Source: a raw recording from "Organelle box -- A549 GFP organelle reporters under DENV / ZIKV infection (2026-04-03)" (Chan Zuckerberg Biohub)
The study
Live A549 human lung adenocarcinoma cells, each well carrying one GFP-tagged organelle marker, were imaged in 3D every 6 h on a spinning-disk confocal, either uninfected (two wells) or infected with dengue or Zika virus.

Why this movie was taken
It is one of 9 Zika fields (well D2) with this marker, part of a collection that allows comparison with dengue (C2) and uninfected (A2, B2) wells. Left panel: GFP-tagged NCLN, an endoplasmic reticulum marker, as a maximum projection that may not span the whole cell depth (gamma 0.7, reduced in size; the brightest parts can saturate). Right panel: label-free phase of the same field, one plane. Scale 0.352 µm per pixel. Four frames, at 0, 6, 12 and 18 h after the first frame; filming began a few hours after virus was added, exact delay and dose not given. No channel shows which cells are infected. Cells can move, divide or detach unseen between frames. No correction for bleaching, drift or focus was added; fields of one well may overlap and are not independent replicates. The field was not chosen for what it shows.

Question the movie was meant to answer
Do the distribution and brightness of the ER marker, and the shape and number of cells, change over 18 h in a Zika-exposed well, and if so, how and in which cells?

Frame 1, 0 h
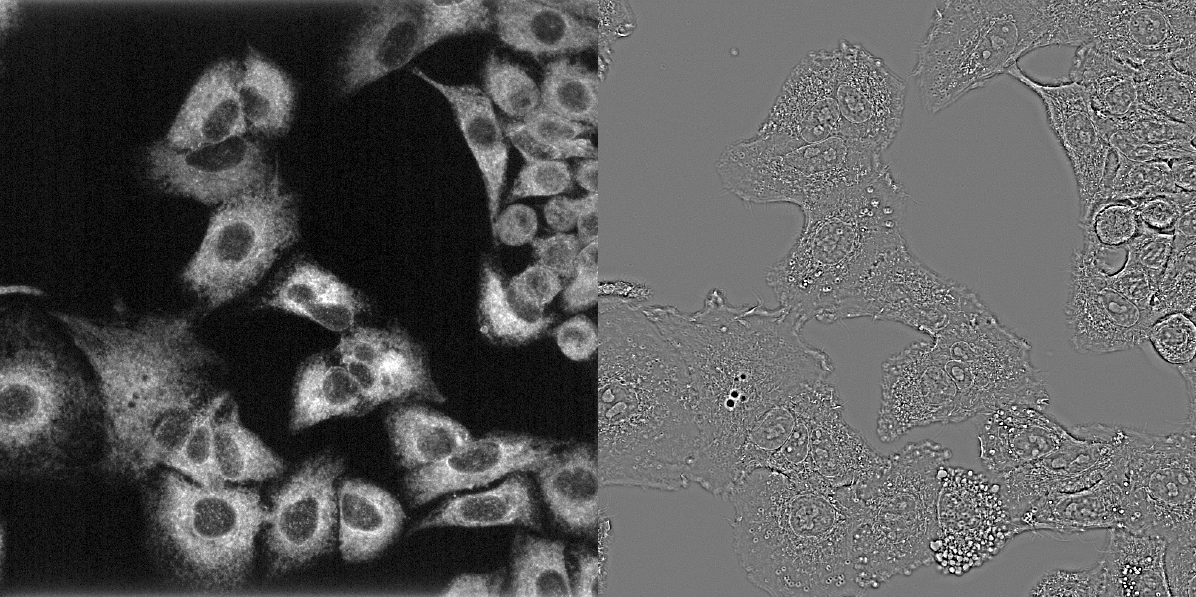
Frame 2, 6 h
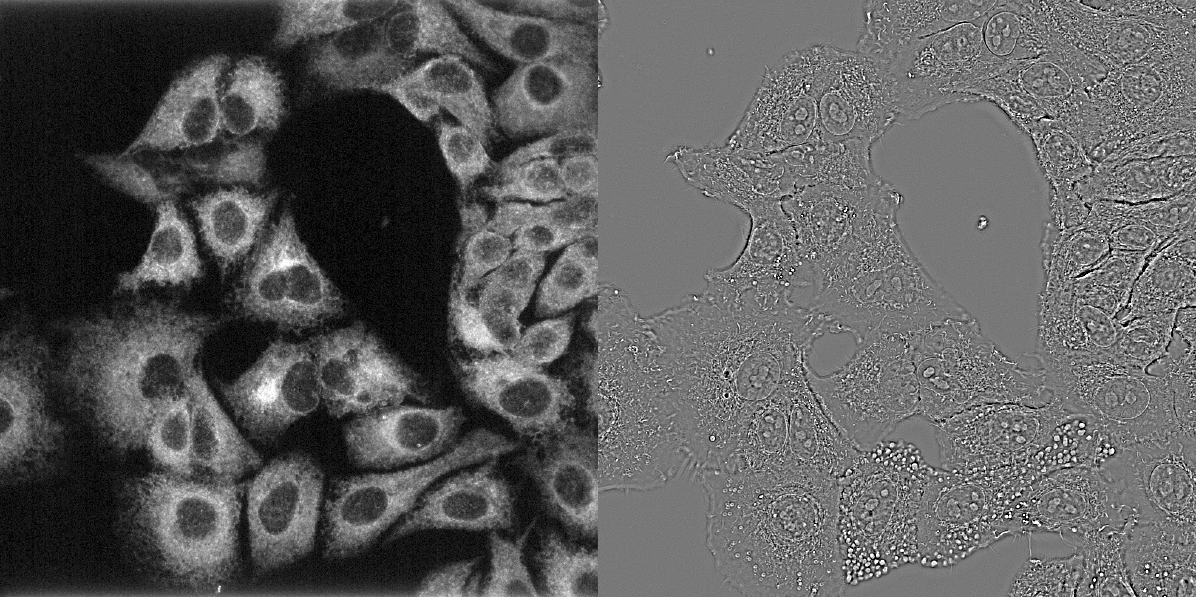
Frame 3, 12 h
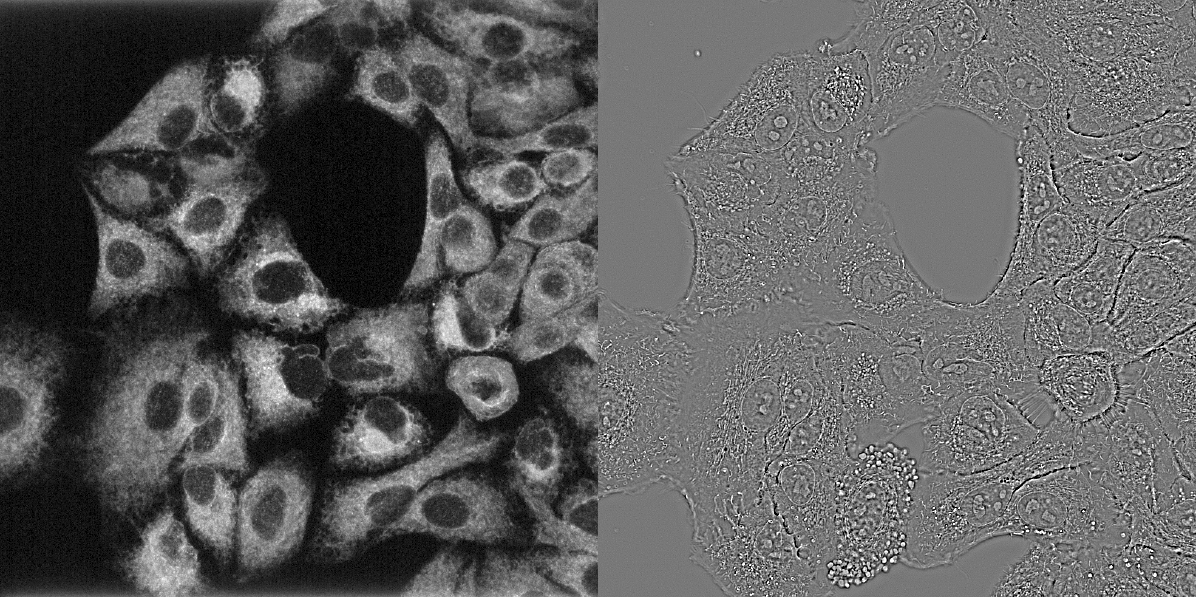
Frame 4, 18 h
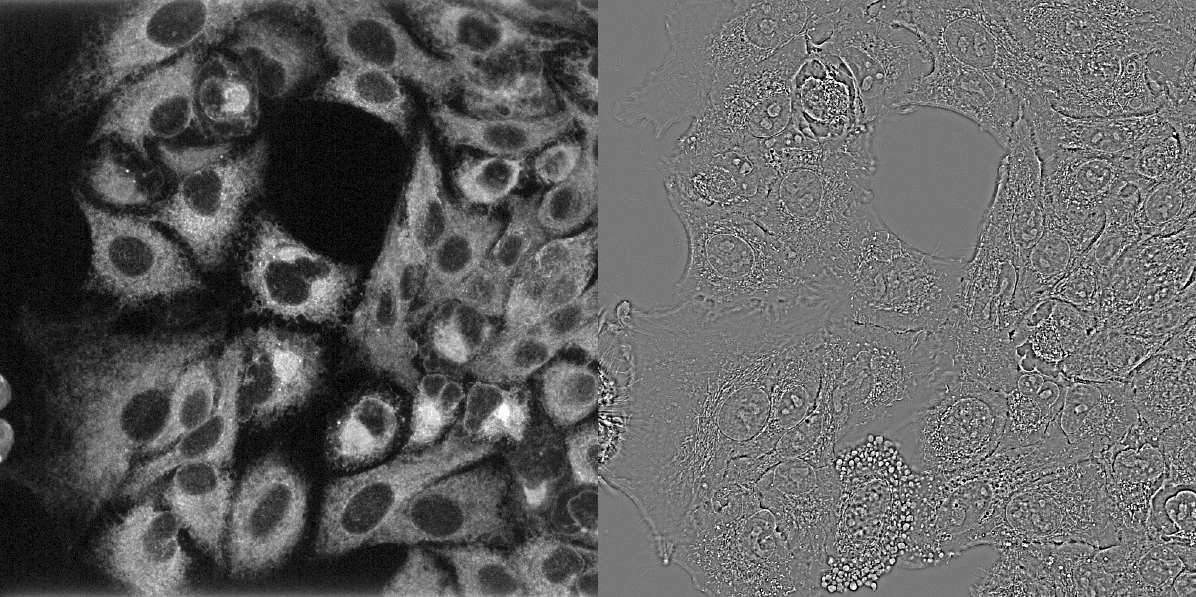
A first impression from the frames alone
NCLN gathers into compact, even-textured masses beside indented nuclei in a growing minority of cells. The frames show graded ER giving way to sharp-edged masses that fit into nuclear indentations. The clearest case is the cell below the central pair: evenly graded at 6 h, patch at 12 h, broader mass at 18 h, if it is the same cell. At 18 h the masses look nearly uniform, unlike the reticular ER around them. Known from other work: Zika can build a compact ER compartment beside a bean-shaped nucleus. Inference: a translocon-associated protein may be retained in such a compartment. Uninfected cells also make one-sided ER, so this is not diagnostic.

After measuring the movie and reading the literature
Some cells pack ER beside dented nuclei
In one Zika-exposed field about 5 of 34 scored cells had their ER marker gathered into one bright lump beside a dented nucleus, which looks like the already described Zika virus factory, but 2 of 55 uninfected cells scored the same and no measurement here tells the two apart.

What is seen. In this Zika-exposed field, 5 of 34 scored nuclei at 18 h had their ER marker drawn into one bright body set in a dent of the nucleus. The measured bodies in frames 2-4 cover 67-113 µm² and peak 2.6-4.7 times above nearby ER; most are unsaturated.

What speaks against a viral reading comes first. No infection stain, second ER marker or 3D stack was available, so cause could not be tested. The control comparison could be run and did not separate the conditions: 2 of 55 uninfected nuclei scored the same, against 7 of 109 over three Zika fields (p=0.72), or 5 of 34 in this field alone (p=0.10). Masses found by the detector at 18 h, 13 Zika and 4 uninfected, did not differ in size, shape, contrast, texture, edge, surrounding ER or nearby nuclear shape (p 0.25-0.96). Four controls give little power, so this is failure to distinguish, not proof of sameness. Dengue gave more detections than Zika, some from debris.

Parts of the first reading fall. The clearest cell already has a patch at 6 h, and masses exist at 0 h. Growth in number is not consistent between fields. Smoothness is largely brightness (median 1.03 of expectation here), edges are no sharper than in uninfected masses, and nuclear indentation is clear by eye in some cells but not in the measurement (p=0.36).

Could the projection have made it? In part. A maximum projection, perhaps not covering the whole cell, can turn a thick perinuclear side into a bright patch. It would not readily make the nucleus concave, but both may simply reflect a compact cell. Saturation and bleaching are unlikely causes.

Best guess. The clearest cells most likely show the known flavivirus replication compartment (about 55%), because published Zika infection does this: a juxtanuclear ER body with a bean-like nucleus by 24 h, one-sided clusters in about 80% of infected A549 cells, and live-imaged bodies of 50-300 µm². That rests on literature, not on a distinction made here. Ordinary one-sided ER in compact cells is a close rival (about 35%).

What is left as new. PMC8699624, the nearest paper opened, already describes the ER body and the dented nucleus. Only the marker, NCLN, and the live A549 setting add to it; a Sec61β reporter has already been shown in Zika-induced dense ER. Specific retention of NCLN is untested. No paper comes with the dataset. The useful lesson is a caution: uninfected A549 cells can look the same.

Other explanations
1) Ordinary one-sided or thick perinuclear ER in compact, rounding or multinucleate A549 cells, summed in a maximum projection: ~35%. For: B2_8 at 18 h has 3 such cells (peak/ER 2.8-3.7, area 109-186 µm²), and no measured feature separates them from the Zika masses. Against: A2_3 scores 0/21; the B2_8 masses tend to be larger, but ZIKV_2 masses reach 134 µm² and the difference is not significant. Without the stack, thickness cannot be excluded.
2) Stress, aggresome-like or dying-cell compaction not specific to viral replication: ~9%. For: shrunken or vesiculated cells in DENV_6 and an enclosed-looking upper cell in ZIKV_6 at 18 h. It overlaps with the viral reading, as Zika itself is reported to trigger aggresome-like clustering in A549.
3) Saturation, bleaching or focus as sole cause: ~1%. Median foreground falls ~10% (0.248 to 0.222); most masses are unsaturated; neighbouring cells in the same frame stay graded.

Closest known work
Nearest: PMC8699624 (opened at passages): Zika in SNB19 cells; calnexin/KDEL-marked ER compacts by 12 h, mature juxtanuclear viroplasm in 79% of infected cells at 24 h, nucleus typically a concave 'bean-like' shape; similar in DENV-2, apparently slower. Same: ER body beside a dented nucleus, similar timescale. Differs: fixed, infection verified, another cell line, not NCLN.
PMC13288479 (opened at passages): A549; one-sided clusters in ~80% of Zika PRVABC59-infected cells at 24 h; calnexin concentrates with West Nile clusters and is symmetric in mock, which B2_8 here does not fully match.
PMC10754076 (opened at passages): live imaging of an ER marker gathering into 50-300 µm² compartments, with vRNA and compartments rising from 16 hpi; also dengue.
PMC7708840 (opened at passages): dense crescent-shaped central ER with ERmoxGFP and Sec61β-GFP in Zika-infected U87.
PMC13517270 (opened at passages): Zika NS3 alone builds a similar ER compartment.
PMC7505659, PMC9630114 (search results only, not opened): NCLN complex/multipass translocon in uninfected biology.
Left as new: only that NCLN-GFP, live in A549, shows such masses; whether they are viral is not shown.

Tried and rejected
Foreground brightness thresholds: pick up thick cells in every condition. Nuclear solidity and angular ER asymmetry: solidity medians at 18 h 0.91-0.95 in all conditions; fraction of nuclei with asymmetry >1.5 at 18 h was 0.39 here, 0.18 and 0.27 in the other Zika fields, 0.42 dengue, 0.21 and 0.22 uninfected, so only this field and dengue stand out; segmentation caught gaps and missed mass cells. Texture as a signature: lost after brightness matching. Time trend: inconsistent. Specificity to Zika: not seen; the strict detector is highest in dengue at 18 h (0.47 per nucleus v 0.05-0.16 in Zika fields), partly from debris and thick cells. Depletion of surrounding ER: main-field median 0.75 of frame median v 0.83 in B2_8, no difference overall (p=0.96). 'B2_8 masses are less compact', in my first draft: withdrawn, solidity is the same (0.93 v 0.95). Pooled strict detections over all frames, 52 per 386 nuclei Zika v 8 per 196 uninfected, point the other way (towards Zika), but recount cells over time and share wells, so are not tested.

